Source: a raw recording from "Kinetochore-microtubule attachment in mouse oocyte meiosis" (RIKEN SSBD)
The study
The authors image live mouse oocytes in meiosis I and ask how the stability of kinetochore-microtubule attachments is regulated over time, including the part played by Aurora B/C kinase.

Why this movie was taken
It is one of many recordings in a set on the Aurora B/C inhibitor AZD1152, and one of two from this session, probably consecutive parts. The archive says the drug was added 3 h after nuclear envelope breakdown, but the frame of addition is not recorded, and this could be an untreated control. Left: confocal maximum projection of 17 planes 1.5 µm apart; green is mEGFP-CENP-C (kinetochores), magenta is H2B-mCherry (chromosomes). Right: transmitted light, middle plane only. Field 30 µm, 0.119 µm per pixel. 42 frames, about 5.07 min apart, 0 to 207.7 min; the stage at time 0 is not recorded. Four frames are missing (black). Whole-field jumps are probably re-centring. Depth is lost in the projection; images are smoothed, contrast is fixed and bleaching is uncorrected. The recording was not selected for an event.

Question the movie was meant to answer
How do the chromosomes and their kinetochores change in appearance, arrangement and position during this part of meiosis, and is any change seen that could relate to Aurora B/C inhibition?

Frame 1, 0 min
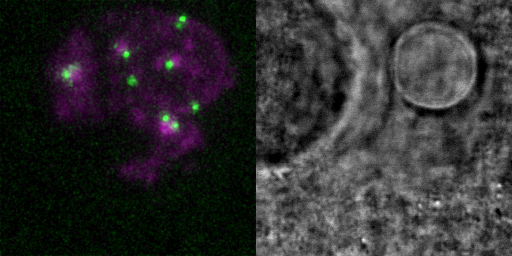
The oocyte is still at the germinal vesicle stage, the long prophase arrest of meiosis I, or just leaving it. H2B marks faint, loosely spread chromatin over a wide nuclear territory, with no compact, separate bivalents yet. Its brighter patches lie beside CENP-C foci and are probably chromocentres, where pericentromeric heterochromatin from several chromosomes gathers. A mouse oocyte has 20 bivalents and about 40 sister-kinetochore pairs, yet CENP-C resolves into only about eight or nine foci, one of them an irregular group, so many centromeres are probably clustered, though projection overlap also lowers the count. The smooth sphere about 10 µm wide within this territory is probably the nucleolus. The larger curved boundary beside it, roughly 20 µm across, bulges toward the nucleus, so it is not the cell edge but a round cytoplasmic inclusion, perhaps an oil droplet left by injection.

Normally, nuclear envelope breakdown releases condensing bivalents into a spindle assembled without centrosomes. Paired sister kinetochores act as one unit, and each bivalent must attach its two homologues to opposite poles. In other work, Aurora B/C destabilises incorrect attachments, while stable attachment builds up over hours. AZD1152 should test that balance, over-stabilising kinetochore fibres, including wrong ones. If this staging is right, a drug added 3 h after breakdown is not yet present, so this nucleus is a pre-treatment baseline.

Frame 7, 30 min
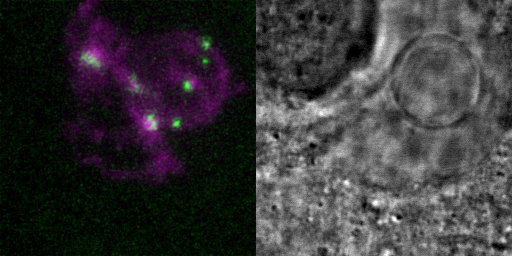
The oocyte has not yet broken down its nuclear envelope, but its nucleus is slowly preparing to: the nucleolus persists and no separate bivalents exist, while the H2B-covered area falls from about 250 to 210 µm² and its signal rises by roughly 15%, as if chromatin were beginning to draw together. In other mouse oocytes whose chromatin surrounds the nucleolus, the nucleus likewise shrinks before breakdown (PMC4016838). H2B also forms a clearer rim matching the nucleolar sphere, so some chromatin probably coats the nucleolus. Several CENP-C foci sit on that rim, as in oocytes where centromeric heterochromatin gathers on the nucleolar surface.

The nuclear contents turn together rather than jostling at random. The well-separated CENP-C foci rotate by about 25° in one direction, most of it after 5 min, and the large round inclusion swings around the nucleus by a similar angle. The whole oocyte or its cytoplasm is therefore probably turning and carrying the nucleus with it. The pair below the nucleolus merges into one irregular group by 25–30 min, and the chromatin lobe below opens into a thin arc, perhaps along the nuclear envelope; turning in depth could produce the merger, so fewer countable foci does not mean lost kinetochores. Nothing here tests Aurora B/C inhibition.

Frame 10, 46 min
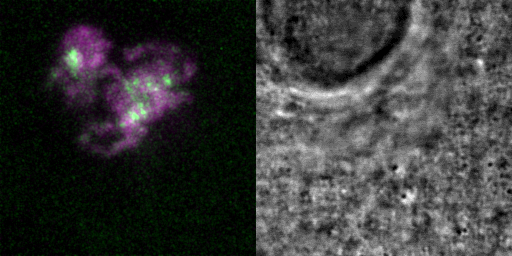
The oocyte has very probably undergone nuclear envelope breakdown, leaving prophase arrest and resuming meiosis I. At 35 min the nucleolar outline is fading and broken, and the diffuse mEGFP-CENP-C that had filled the nucleus is gone, so the envelope may already be leaking; by 46 min the nucleolus and smooth nucleoplasm have disappeared and granular cytoplasm fills much of their place. The large round inclusion persists. Rising CDK1 activity, known from other work to dismantle lamina and nucleolus, probably drives this.

Between 35 and 46 min the chromatin draws in from about 22 to 15–17 µm across, and H2B brightens into thicker loops and clumps, consistent with condensation. A CENP-C haze also spreads over the chromatin itself: it rises severalfold while H2B rises only about 1.5-fold, so packing alone hardly explains it. The breached envelope probably lets cytoplasmic mEGFP-CENP-C reach and bind chromatin. CENP-C also resolves into many smaller foci, mostly in the central mass, suggesting clustered centromeres are separating; one large group remains in the outlying lobe. Early microtubules or actin could gather the chromosomes, but neither is labelled.

If breakdown falls at 35–46 min, drug addition three hours later would come at about 215–226 min, after this recording ends. Any changes here would then be pre-treatment behaviour.

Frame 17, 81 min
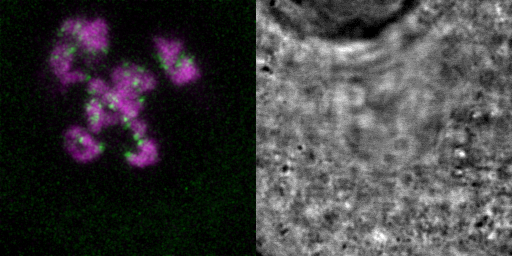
The oocyte is resolving its condensing chromatin into individual bivalents, as expected of prometaphase and supporting breakdown at 35–46 min. Condensin probably compacts the axes: the loose H2B loop below the central mass tightens modestly and brightens into a thick-walled ring. It carries two CENP-C foci, so it may be a single bivalent closed by two crossovers, with one focus per homologue, though projection could join two chromosomes.

Clustered centromeres separate too. The large CENP-C group in the outlying lobe stays intact at 56 min, loosens at 61 and is dispersed by 71, leaving many small foci along the chromatin edges. This suggests chromocentres come apart as their chromosomes condense. The CENP-C haze on the chromatin fades meanwhile, which also makes single foci easier to see.

The chromosomes spread as they compact. The outline around the whole set grows by about a third between 46 and 71 min, its longest span rising from about 17 to 20 µm, while the H2B-covered area stays similar or falls slightly. The new gaps therefore come from spreading and compaction together, and one group clearly detaches from the central mass by 81 min. No belt or plate has formed, and foci show no consistent bipolar orientation, so attachment cannot be judged here.

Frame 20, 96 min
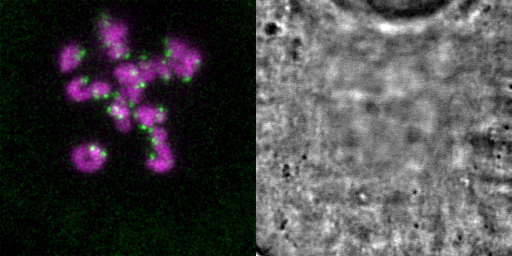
The oocyte is still in early prometaphase, about 50 to 60 min after the inferred breakdown, and its bivalents are continuing to separate. The arc of chromatin at the upper left opens at 86 to 91 min into discrete bodies, each with its own CENP-C foci. The central mass also divides into narrower, brighter units with foci mostly at their edges. Ongoing condensation probably does this, perhaps helped by early microtubule pushing.

The chromosomes move without a shared direction. The group that had detached by 81 min comes back into contact with the central mass in projection, while the ring-shaped body is left farther out. Its central hole narrows, and its two foci go from about 2.5 to 1.5 µm apart. That gives no sign of homologous kinetochores being pulled toward opposite poles, although rotation could shorten the spacing.

The whole set still spans 17–18 µm with no belt or plate, so stable biorientation is not evident. On the inferred timing, this precedes AZD1152.

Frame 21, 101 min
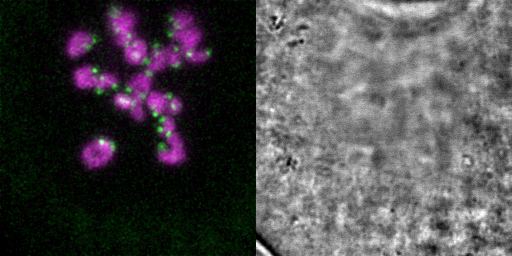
The oocyte's bivalents are still spreading apart in early prometaphase. The shared shift of about 1.5 µm is not chromosome transport, because the large round inclusion in the cytoplasm moves in roughly the same direction. Allowing for it, a chromosome body leaves the central mass and meets the upper chain in projection, about 1 µm away. The mass behind it opens into narrower units, and the compact upper-right group unfolds into lobed bodies. The ring-shaped body also falls slightly farther behind, so the set spans about 19 rather than 18 µm.

On several outer bodies, CENP-C foci face the interior while the arms point outward. In other mouse oocytes, microtubules first assemble into an apolar, spherical spindle and chromosomes travel over its surface (PMC12457643); a similar ball pushing arms outward is probable here, though unlabelled.

The ring's two foci stay on one side, about 1.4 µm apart, giving no sign of bipolar stretch. No belt has formed, and Aurora B/C inhibition remains untested.

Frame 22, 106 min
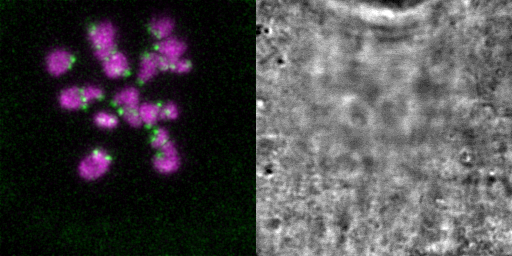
The bivalents are still individualising and settling into a looser, more radial array. After discounting a field shift of about 2 µm, the small, dense body pulls clear of the central mass, leaving a gap of roughly 1 µm, and the inner body of the upper-right group also loses contact with it. The array's overall span barely changes, so chromosomes are redistributing within it rather than expanding outward.

Most bodies also turn together by about 5–10° in projection. That is probably the forming spindle or the whole oocyte rotating, not kinetochore-driven transport.

CENP-C foci on several outer bodies still face inward, strengthening the case for arms being pushed outward around an unlabelled microtubule ball. The ring's hole is no longer visible, through compaction or tilt, yet its foci stay on the inner side, about 1.6 µm apart, giving no convincing sign of bipolar stretch. No closed belt has formed, and nothing yet reports on Aurora B/C.

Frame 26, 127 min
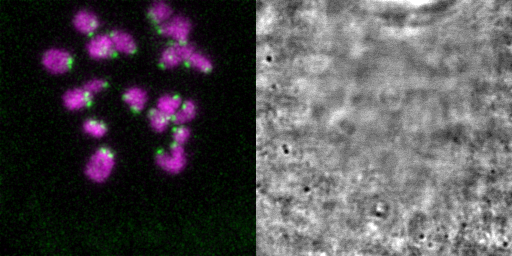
The oocyte's bivalents are moving outward into an open, ring-like array, about 80–90 min after the inferred breakdown. The central mass loosens into lobes by 117 min. By 127 min one bivalent, with two CENP-C foci, stands alone near the centre, while its former neighbours join the lower-right group. The upper-left chain turns and releases its outermost body by 122 min. The whole set, which had spread only slightly since about 71 min, now expands faster, from about 17 × 19 to 20 × 21 µm.

Most foci still face the emptier interior, with arms outward, as expected if a growing, unlabelled microtubule ball pushes arms while holding kinetochores near its surface. In other mouse oocytes chromosomes move over such a ball toward the rim of the future equator, forming the prometaphase belt (PMC12457643), so this may be an early, incomplete belt seen partly end-on. The formerly ring-shaped bivalent's foci lie only about 0.9 µm apart, against 1.6 before. There is no visible stretch, but projection would hide pulling along the depth axis, so biorientation remains undecided. On this timing, AZD1152 is still absent.

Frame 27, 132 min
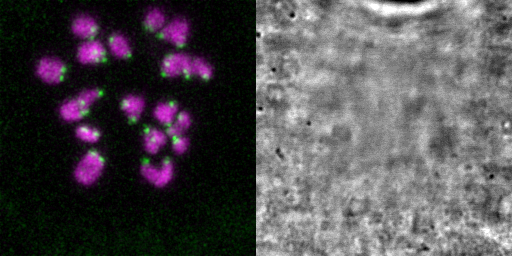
The oocyte's bivalents continue separating from their neighbours, now about 86–97 min after inferred breakdown. After discounting a field shift of roughly 1 µm, which the large cytoplasmic inclusion broadly shares, the lower-right group breaks up: one bivalent moves about 1.4 µm away from its upper neighbour, and the U-shaped body slips off its small neighbour by a similar distance. In the upper left, two touching bodies also part. The whole set barely widens, so this is mostly redistribution within the open array, probably by lateral transport along unlabelled microtubules.

The U-shaped body is probably one bivalent whose homologues join at its outward bend. Its two CENP-C foci sit at the inward-facing tips, and their spacing grows from about 1.9 to 2.5 µm. That could be early opposing pull, but opening or tilting of the U would look the same. No other bivalent shows clear stretch, so stable biorientation is unproven.

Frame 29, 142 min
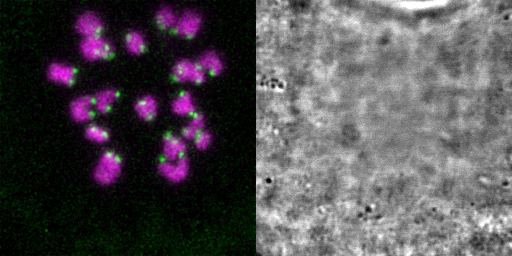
The oocyte is still sorting bivalents within its open prometaphase array, about 96–107 min after the inferred breakdown. Most of the roughly 1.5 µm displacement is shared with the large cytoplasmic inclusion, so it is not chromosome transport. Beyond that shift, a two-lobed mass on the left resolves into two bodies, probably separate bivalents, each with two CENP-C foci. On the right, one bivalent slides about 1 µm along the array while its former neighbour moves the other way until it overlaps the U-shaped bivalent. The overall span stays near 21 µm, so local, probably microtubule-based movement continues without expansion.

The U's CENP-C spacing falls from 2.5 to 2.0 µm, then recovers to about 2.3, weakening the earlier hint of progressive stretch. The central and right bivalents keep foci at opposite ends, about 2.0 and 2.5 µm apart. They may be under opposing pull, but spacing is not growing and the U lies almost crosswise to them, so no shared spindle axis is evident.

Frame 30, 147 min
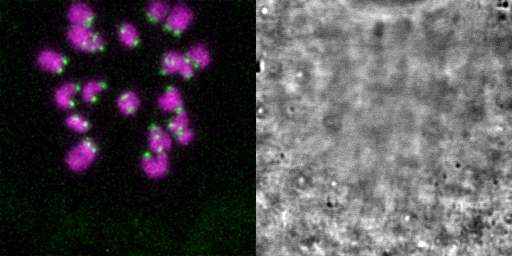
The oocyte holds its bivalents in the open prometaphase array, about 101–112 min after the inferred breakdown. Beyond a field shift near 2 µm, the set turns together by roughly 3–5° in projection, in a common rotational pattern, while its span stays near 20–21 µm. So uniform a turn is probably the whole oocyte or the spindle rolling slightly, rather than chromosomes being driven individually.

Local movements are small. The two bivalents on the left part, leaving a narrow gap. The large lower-left body swings about 15° more than the array, undoing an opposite swing over the previous five minutes, so it rocks in place with its CENP-C foci still facing inward. Both probably reflect continuing contact with unlabelled microtubules.

Homologous kinetochores show no coordinated stretch. The U-shaped bivalent closes and its foci approach, from about 2.3 to 1.6 µm, so its earlier widening was probably bending or tilt. The outer left bivalent's spacing instead rises from about 1.6 to 1.9 µm, and the central one is unchanged. Biorientation remains unproven, and AZD1152 is probably still absent.

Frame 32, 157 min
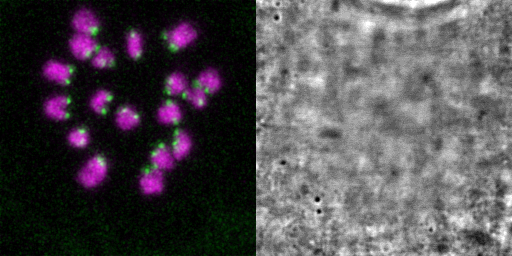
The oocyte is still resolving and reorienting single bivalents in prometaphase, about 111-122 min after the inferred breakdown. After discounting a field shift of roughly 1.7 µm, the two left-hand bivalents part by a further 2 µm or so, and joined masses at upper left and right open into separate bodies. About 18 bodies are now countable, close to the expected 20 bivalents. Two bodies at upper right and two at lower right now appear as one each, probably through overlap or tilt. The array widens only slightly, so unlabelled microtubules are probably mainly shuffling chromosomes within it.

Kinetochore geometry still disagrees between bivalents. The slender upper one carries CENP-C at both ends, and their spacing goes from about 2.2 to 2.0 to 2.5 µm, so opposing pull is possible. The right one shortens to about 2.3 µm, and the central bivalent's foci, formerly at opposite ends, now share one side. The central bivalent was therefore probably not stably bioriented, unless it simply rolled. AZD1152 is probably still absent.

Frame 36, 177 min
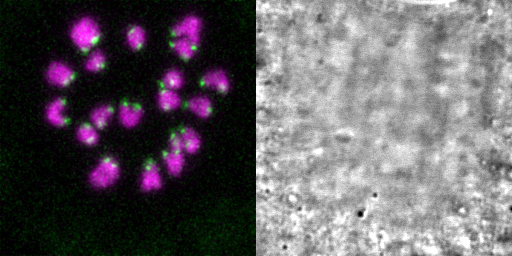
The oocyte is still in prometaphase about 131–142 min after inferred breakdown, with its bivalents individualised but not congressed. The upper-right body opens into two, and the lower-right one resolves into two partly overlapping bodies by 172–177 min, which supports the earlier view that each hid a pair. Counting the merged upper-left body as two gives about 20, the full complement.

Two inner bivalents steadily approach, from about 5 to 2.7 µm apart, while two on the right come into contact. With the span unchanged at 21–22 µm, this looks like local transport on unlabelled microtubules.

Opposing pull may be starting but is not sustained. The outer-left bivalent opens into a C as its CENP-C spacing rises from about 1.7 to 2.7 µm, then falls to 2.2; the slender upper one rises to about 3.0, then drops to 2.1. Tilt could do the same. The central bivalent's foci stay on one side, and no shared axis or plate appears. AZD1152 is probably still absent, so this is unstable attachment without the drug. It is also slow: in two sister oocytes from the same session, some bivalents are already drawn out with kinetochores 4–5 µm apart at this age. In other work, control spindles start to elongate about 2 h after breakdown (PMC12457643), so the lag is modest.

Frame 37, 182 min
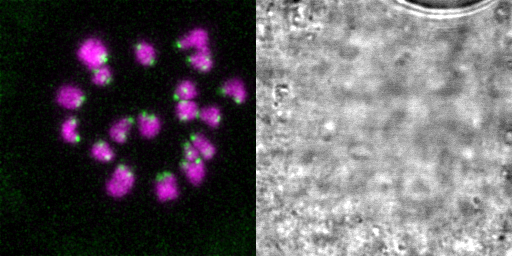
The oocyte is still in prometaphase, about 136-147 min after inferred breakdown, and its bivalents keep making and losing neighbours without settling into a plate. Most of the displacement, roughly 2 µm, is shared with the large cytoplasmic inclusion, and the array also turns by about 3°, so neither is clearly spindle-driven. The span stays near 21-22 µm.

Local movement reverses. The two inner bivalents that had approached to 2.7 µm draw apart to about 3.3 µm, while on the right an outer bivalent moves about 0.8 µm inward until its CENP-C focus meets its neighbour. Such back-and-forth fits transient, probably lateral contacts with unlabelled microtubules.

CENP-C spacing gives no coordinated stretch: the slender upper bivalent recovers to about 2.4 µm, the outer-left one slips to 2.0-2.2 µm, and the central one narrows from about 1.4 to 1.0 µm, its foci still on one side. Tilt could account for these, so biorientation remains unproven. AZD1152 is probably still absent.

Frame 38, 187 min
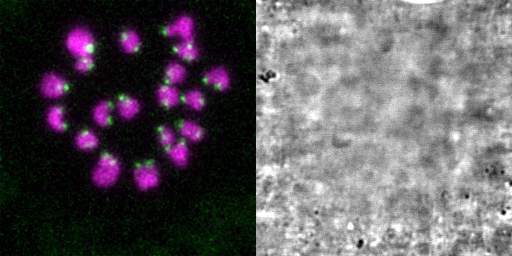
The oocyte remains in prometaphase, about 141-152 min after inferred breakdown, still parting neighbouring bivalents without gathering them into a plate. Most of the roughly 2.3 µm displacement is shared across the array and with the large cytoplasmic inclusion, so it is not chromosome transport.

Beyond that shift, the small body in the lower-right group moves inward and parts from its outer neighbour, their centres going from about 1.6 to 3.0 µm apart, while it still touches the bivalent below in projection. Two stacked bodies on the right also part, from about 2.2 to 2.9 µm. With the span unchanged, this is probably local sliding on unlabelled microtubules, although tilt could contribute.

The inner left bivalent bends into a C: its CENP-C foci, previously nearer opposite ends, now share one side, and their spacing falls from about 2.1 to 1.7 µm. The outer-left spacing holds near 2.1 µm. These differences again argue against coordinated stretch, and AZD1152 is probably still absent.

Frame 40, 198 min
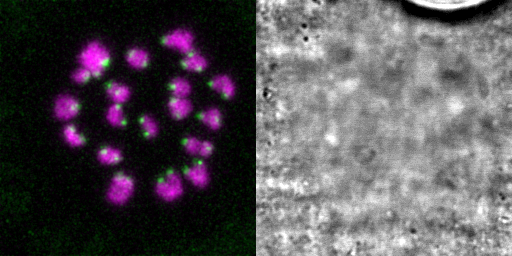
The oocyte is still in prometaphase, about 152-163 min after inferred breakdown, but interior bivalents now make larger moves without forming a plate. The array shares a shift of roughly 2.3 µm, broadly with the large cytoplasmic inclusion, and turns by about 5°; its span stays near 21-22 µm.

Beyond that, the small lower-right bivalent continues inward, by about 2 and then 2.5-3 µm, leaving its neighbours. Its CENP-C foci lead, suggesting kinetochore-led transport along unlabelled microtubules. The central bivalent travels about 4 µm in a similar direction and contacts the inner left one, so rolling of the chromosome-bearing spindle could explain part of both moves.

Opposing pull remains local and uncertain. The right-hand bivalent just above the lowest group becomes waisted as its foci separate from about 2.3 to 2.8 µm, perhaps through stretch or tilt. The transported bivalent keeps both foci on one side, so it is not visibly bioriented. AZD1152 is probably still absent.

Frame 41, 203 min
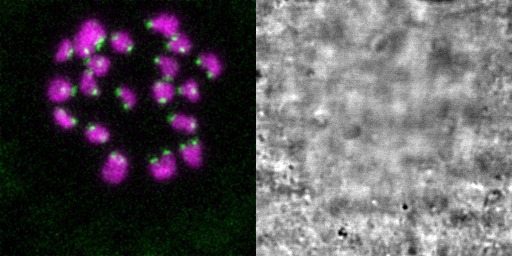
The oocyte remains in prometaphase, about 157-168 min after inferred breakdown, and its array of bivalents is probably rolling in depth. Beyond a shared shift of about 3 µm, broadly with the large cytoplasmic inclusion, the transported bivalent and the two inner-left ones move together by roughly 1-2 µm, while many outer bodies lag. Chromosomes on one face of a turning, rounded spindle would move this way, which weakens the 198 min suggestion of kinetochore-led transport.

Local separation also continues: the small upper-left bivalent parts from its large neighbour, their centres going from about 2.3 to 3.3 µm. That neighbour now shows at least three CENP-C foci, supporting two overlapping bivalents.

The waisted right-hand bivalent becomes a smooth oval, yet its foci stay about 2.7 µm apart, so opposing pull remains possible. The lower inner-left spacing rises from about 2.0 to 2.3 µm, but the slender upper one stays near 2.1. No plate or shared axis appears, and AZD1152 is probably still absent.

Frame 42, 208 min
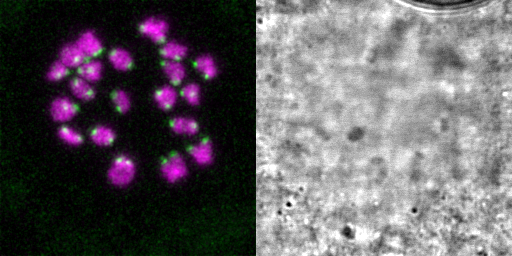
The oocyte ends the recording in prometaphase, about 162-173 min after inferred breakdown, with 20 bodies now distinguishable, the expected bivalent count. The large upper-left mass opens into two lobed bodies, confirming that it held an overlapping pair.

The array shifts by roughly 1 µm and turns by about 6° while its span stays near 20 µm. Granules below move the same way as the lower bivalents, so the whole oocyte probably turned. The two inner-left bivalents lag behind outer ones there, consistent with continued rolling in depth.

Opposing pull remains possible on individual bivalents: the slender upper one's CENP-C spacing rises from about 2.1 to 2.4 µm, and several on the left have their foci along roughly similar diagonals. The lowest right bivalents lie crosswise, however, and the central one keeps both foci on one side, so a shared spindle axis is unproven. Separate bodies are still compact, about 3 × 2.4 µm, with foci typically 1.9 µm apart; stretched bivalents seen end-on should look narrow with superimposed foci, so viewing angle alone is an unlikely explanation. Two sister oocytes from the same session have by this age drawn many bivalents out to 4–5 µm and gathered them into a narrower, plate-like array. This oocyte therefore lags at the step where the spindle elongates and stretches homologues. If breakdown is timed correctly, that lag precedes AZD1152 and is not evidence of Aurora B/C inhibition.

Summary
The oocyte begins in prophase arrest, its chromatin diffuse and many centromeres clustered, some on the nucleolar surface. Over 0-30 min its nuclear contents turn together by about 25° and the chromatin begins to contract. Nuclear envelope breakdown is inferred at 35-46 min from loss of the nucleolus and smooth nucleoplasm, with possible leakage by 35. A CENP-C haze then coats the chromatin and slowly fades, as in two sister oocytes, probably because cytoplasmic protein gains access. Chromatin condenses, and the large CENP-C clusters split into many foci by 71 min. Bivalents spread and individualise, move outward fastest at 106-127 min, and remain in an open array 20-22 µm across. About 20 bodies, the expected bivalent count, are distinguishable at 208 min. Unlabelled spindle microtubules probably do this sorting, pushing arms outward while kinetochores stay on the inner side. Kinetochores must then capture opposite poles, but no sustained, coordinated stretch appears, and no plate or anaphase follows.

Other control oocytes build a spherical spindle first and elongate it from about 2 h after breakdown, which stretches homologues (PMC12457643). The sister oocytes from this session stretch bivalents to 4-5 µm from about 80-100 min after their own breakdown and gather a plate-like array; this one does not within about 165 min. Its bivalents stay compact with foci about 1.9 µm apart, so an end-on view of a stretched plate is unlikely, though a prometaphase belt seen partly end-on remains possible.

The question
The movie answers the first part well in projection and the inhibitor part not at all. Chromosome and kinetochore changes are clear: diffuse chromatin with about eight or nine foci (0 min), crowded bivalents with many foci (96 min), then an open array with foci often facing inward (142, 182 and 208 min). CENP-C spacing fluctuates on single bivalents, never beyond about 3 µm, but tilt can explain this, so attachment stays unresolved. Three hours after the inferred breakdown falls at about 215-226 min, beyond the last frame. A recording of another oocyte from the second part of the session opens with bivalents already stretched, which fits its following this part, but does not date the drug. If the timing holds, everything here precedes AZD1152; the probable continuation and a matched control are needed. The lack of stretch resembles neither sister, yet no change can be assigned to Aurora B/C inhibition.

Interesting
1. Centromere clusters come apart unevenly: the outlying lobe's large CENP-C group survives to 56 min and disperses by 71 min, while foci elsewhere have already separated. Condensation may disperse chromocentres locally. Moderately sure. Test by tracking labelled satellite DNA in three dimensions with condensin depleted.

2. Inward kinetochores and outward arms persist on many outer bivalents from about 101 min to the end. This suggests arm pushing around a microtubule ball or belt. Fairly sure of the pattern, less of the cause. Label microtubules, depolymerise them, or disrupt the chromokinesin Kid, and measure orientation in the full stack.

3. This oocyte keeps the open, unstretched array for over an hour after its sisters have begun to stretch theirs, although all three broke down their envelopes within about 15 min of one another. Its spindle may be slow to become bipolar, before any drug. Fairly sure of the lag, unsure of the cause. Label microtubules and measure spindle aspect ratio and homologue spacing in three dimensions across many untreated oocytes; such natural spread matters when judging an inhibitor.

